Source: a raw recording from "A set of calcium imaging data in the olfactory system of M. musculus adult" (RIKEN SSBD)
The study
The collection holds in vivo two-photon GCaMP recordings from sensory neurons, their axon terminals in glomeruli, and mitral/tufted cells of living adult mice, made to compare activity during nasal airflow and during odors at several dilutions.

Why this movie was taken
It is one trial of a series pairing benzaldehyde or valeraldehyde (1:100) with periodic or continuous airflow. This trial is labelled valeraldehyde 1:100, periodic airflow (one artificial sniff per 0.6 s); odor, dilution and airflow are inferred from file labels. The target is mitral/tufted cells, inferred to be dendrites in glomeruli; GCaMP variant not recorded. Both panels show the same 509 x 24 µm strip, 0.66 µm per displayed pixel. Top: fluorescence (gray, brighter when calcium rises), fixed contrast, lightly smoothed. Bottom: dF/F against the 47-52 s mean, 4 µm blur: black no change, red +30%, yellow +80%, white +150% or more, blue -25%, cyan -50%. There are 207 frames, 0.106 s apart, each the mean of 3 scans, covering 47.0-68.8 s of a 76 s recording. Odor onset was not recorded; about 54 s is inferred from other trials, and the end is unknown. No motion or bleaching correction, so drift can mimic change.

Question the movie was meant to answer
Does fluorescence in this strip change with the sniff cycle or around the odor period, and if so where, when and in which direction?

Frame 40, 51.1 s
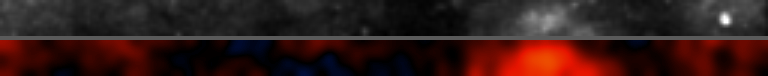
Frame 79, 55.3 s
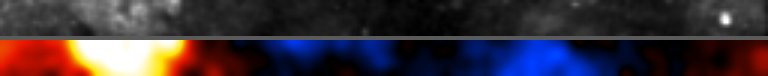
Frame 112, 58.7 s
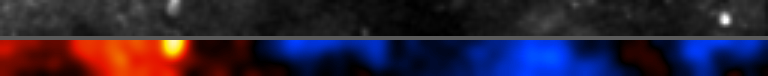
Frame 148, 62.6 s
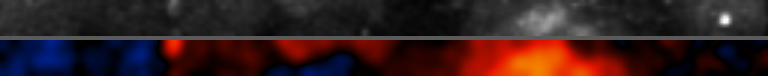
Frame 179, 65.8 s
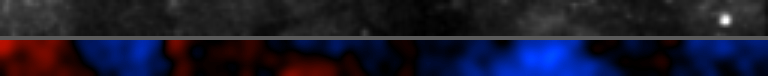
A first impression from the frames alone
The tuft loses a beat one sniff after the odor starts and again one sniff after it stops. The tuft still rises, weakly, with the first odor burst at 54.6 s and fails at the second (55.3 s). It still responds weakly near 60.0-60.1 s, with the last odor burst, and fails at the next beat (60.7-61.2 s). In between it keeps beating at about half height. Two brief failures flanking a milder steady weakening look like a response to a change in odor rather than to its presence. Each failure could be inhibition, altered sensory input, or a flow disturbance at valve switching; zones that still rise with the sniff argue against a wholly missing air pulse. The notes say a repeat trial shows both lost beats.

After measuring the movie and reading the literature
Air-driven glomerulus skips beats when odor starts, stops
A small patch of the mouse olfactory bulb that pulses with every artificial sniff nearly skipped one pulse just after an odor seemed to start and skipped another just after it seemed to end, in both of two trials; the air was still arriving at the second skip, but a weakened puff of air could explain the first.

What would decide the cause is missing: nasal flow, valve times, a blank-odor trial and sensory-axon imaging. What follows is a firm observation with an uncertain explanation.

Before odor, a glomerular tuft rises with every artificial sniff, with no odor added. Beats are regular: 0.80 +/- 0.03 dF/F here, 0.82 +/- 0.04 in the repeat. When valeraldehyde arrives, inferred at about 54.5 s, the tuft gives one weaker, early beat and then almost none: 0.11 and 0.00. It continues at about three quarters of normal, not half. After the last odor burst the next beat is absent in both trials; recovery is partial, then overshoots to 120-136%. These four events stand apart from 62 other beats, none below 0.54. Focus change, saturation and three-scan averaging do not produce them, though the image shifts by 0.3-0.8 px at offset. At onset the trace is falling, so a beat of up to about a quarter of normal could hide there.

Was the air still arriving? The clock, period 0.5985 s, runs on unchanged. After odor, middle columns beat fully and on time in both trials, so air was probably present. At onset the answer is weaker than I first thought. About half of air-driven columns lose the second beat (12 of 25, 15 of 26), and the only ones keeping it are in odor-excited zones. A weakened pulse after valve opening is therefore not excluded, and the early first response in periodic and continuous trials fits such a disturbance.

The first reader's idea of a response to change is partly supported. Timing fits, but the two losses differ in shape, beats are also reduced between them, and benzaldehyde (one trial) stops the rhythm lastingly. Under continuous flow (one trial) valeraldehyde excites this tuft on every pulse, so the odor is not simply inhibitory.

I favour inhibition from neighbours with a post-odor pause and rebound (about 45%, inferred), ahead of a flow disturbance (27%) and sensory adaptation (25%).

The nearest paper I opened reports sniff-to-sniff change coding; OFF responses and adaptation are also known. What is left as new is the paired reduction of air-driven beats in two trials of one field. The probable source, Iwata et al. 2017, could not be read.

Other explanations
1. Weak or distorted air pulse at valve switching (about 27%). For: first tuft beat about 0.1 s early in 3 of 3 periodic trials; first tuft rise at 54.57-54.59 s in 3 of 3 continuous trials, and the first interval is 0.69 s rather than about 0.6 s in the tuft of Val93 and the 72-150 zone of Bz88 and Bz89; about half or more of air-driven columns lose the same beats; after benzaldehyde the rhythm returns about 0.3 s out of phase, and 20 of 24 columns lose the beat at 60.72 s. Against: clock unchanged in both valeraldehyde trials; middle zones beat strongly at 60.7 s, so a wholly absent pulse is unlikely there. At 55.3 s a weakened pulse is NOT excluded.

2. Adaptation or refractoriness of sensory neurons (about 25%). For: in 2 of 2 continuous benzaldehyde trials the tuft responds once (0.67, 0.61), then only 0.07-0.19; silencing outlasts benzaldehyde. Against: strong pulses in Val93 show no second loss and only a -7% undershoot afterwards.

3. Movement, focus, averaging or display (about 3%). Offset shift of 0.3-0.8 px is the one adverse measurement; puncta brightness is stable, a re-averaged beat keeps about 80%, nothing is saturated.

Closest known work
Nearest opened: PMC6397952 (Parabucki 2019; selected passages): mitral/tufted spiking that represents sniff-to-sniff concentration change. Same: a one-sniff signal of change. Differs: there most cells fire more for increases and less for decreases; here air-driven beats are reduced after both onset and offset. Left as new: only the pair of reduced air beats in 2 trials of one field, with cause unknown.
PMC3578271 (opened, passages): juxtaglomerular neurons with OFF and inhibited responses, a possible source of offset inhibition; no skipped air beats in projection neurons in the passages read.
PMC6597857 (opened, passages): artificial inhalation; inhalation-linked suppression uncommon; clean-air responses in 9.5% of superficial tufted cells and 0 of 89 mitral cells. Differs: single slow inhalations.
PMC5719977 (opened, passages): adaptation and mixture suppression in mitral cells; odor backgrounds, not airflow.
PMC12506969 (opened, passages): airflow sensing in the bulb; cites Iwata 2017 for glomerulus-specific sniff-driven rhythm.
PMC8059884 (not opened, abstract): diverse timing of glutamate input to mitral/tufted cells.
PMC6596515 (Wu 2017): tried, not in the collection.

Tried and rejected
My earlier claim that the skipped beat depends on location, and that other zones exclude a flow fault at onset: withdrawn after the column census. Wholly missing air pulse at offset: unlikely. Clock skip or reset in valeraldehyde trials: rejected; benzaldehyde does show a later phase change. Saturation, focus and frame averaging: rejected; a small offset shift remains. A second beat hidden by a slow decay: limits it to about 25% of normal or less, not zero. Valeraldehyde as purely inhibitory or purely excitatory for this tuft: neither fits. A rule for all odors: rejected by Bz90 (1 trial). One beat lost everywhere at offset: rejected by the far-right zone. A first period fit using 0.6255 s was wrong and replaced with 0.5985 s.

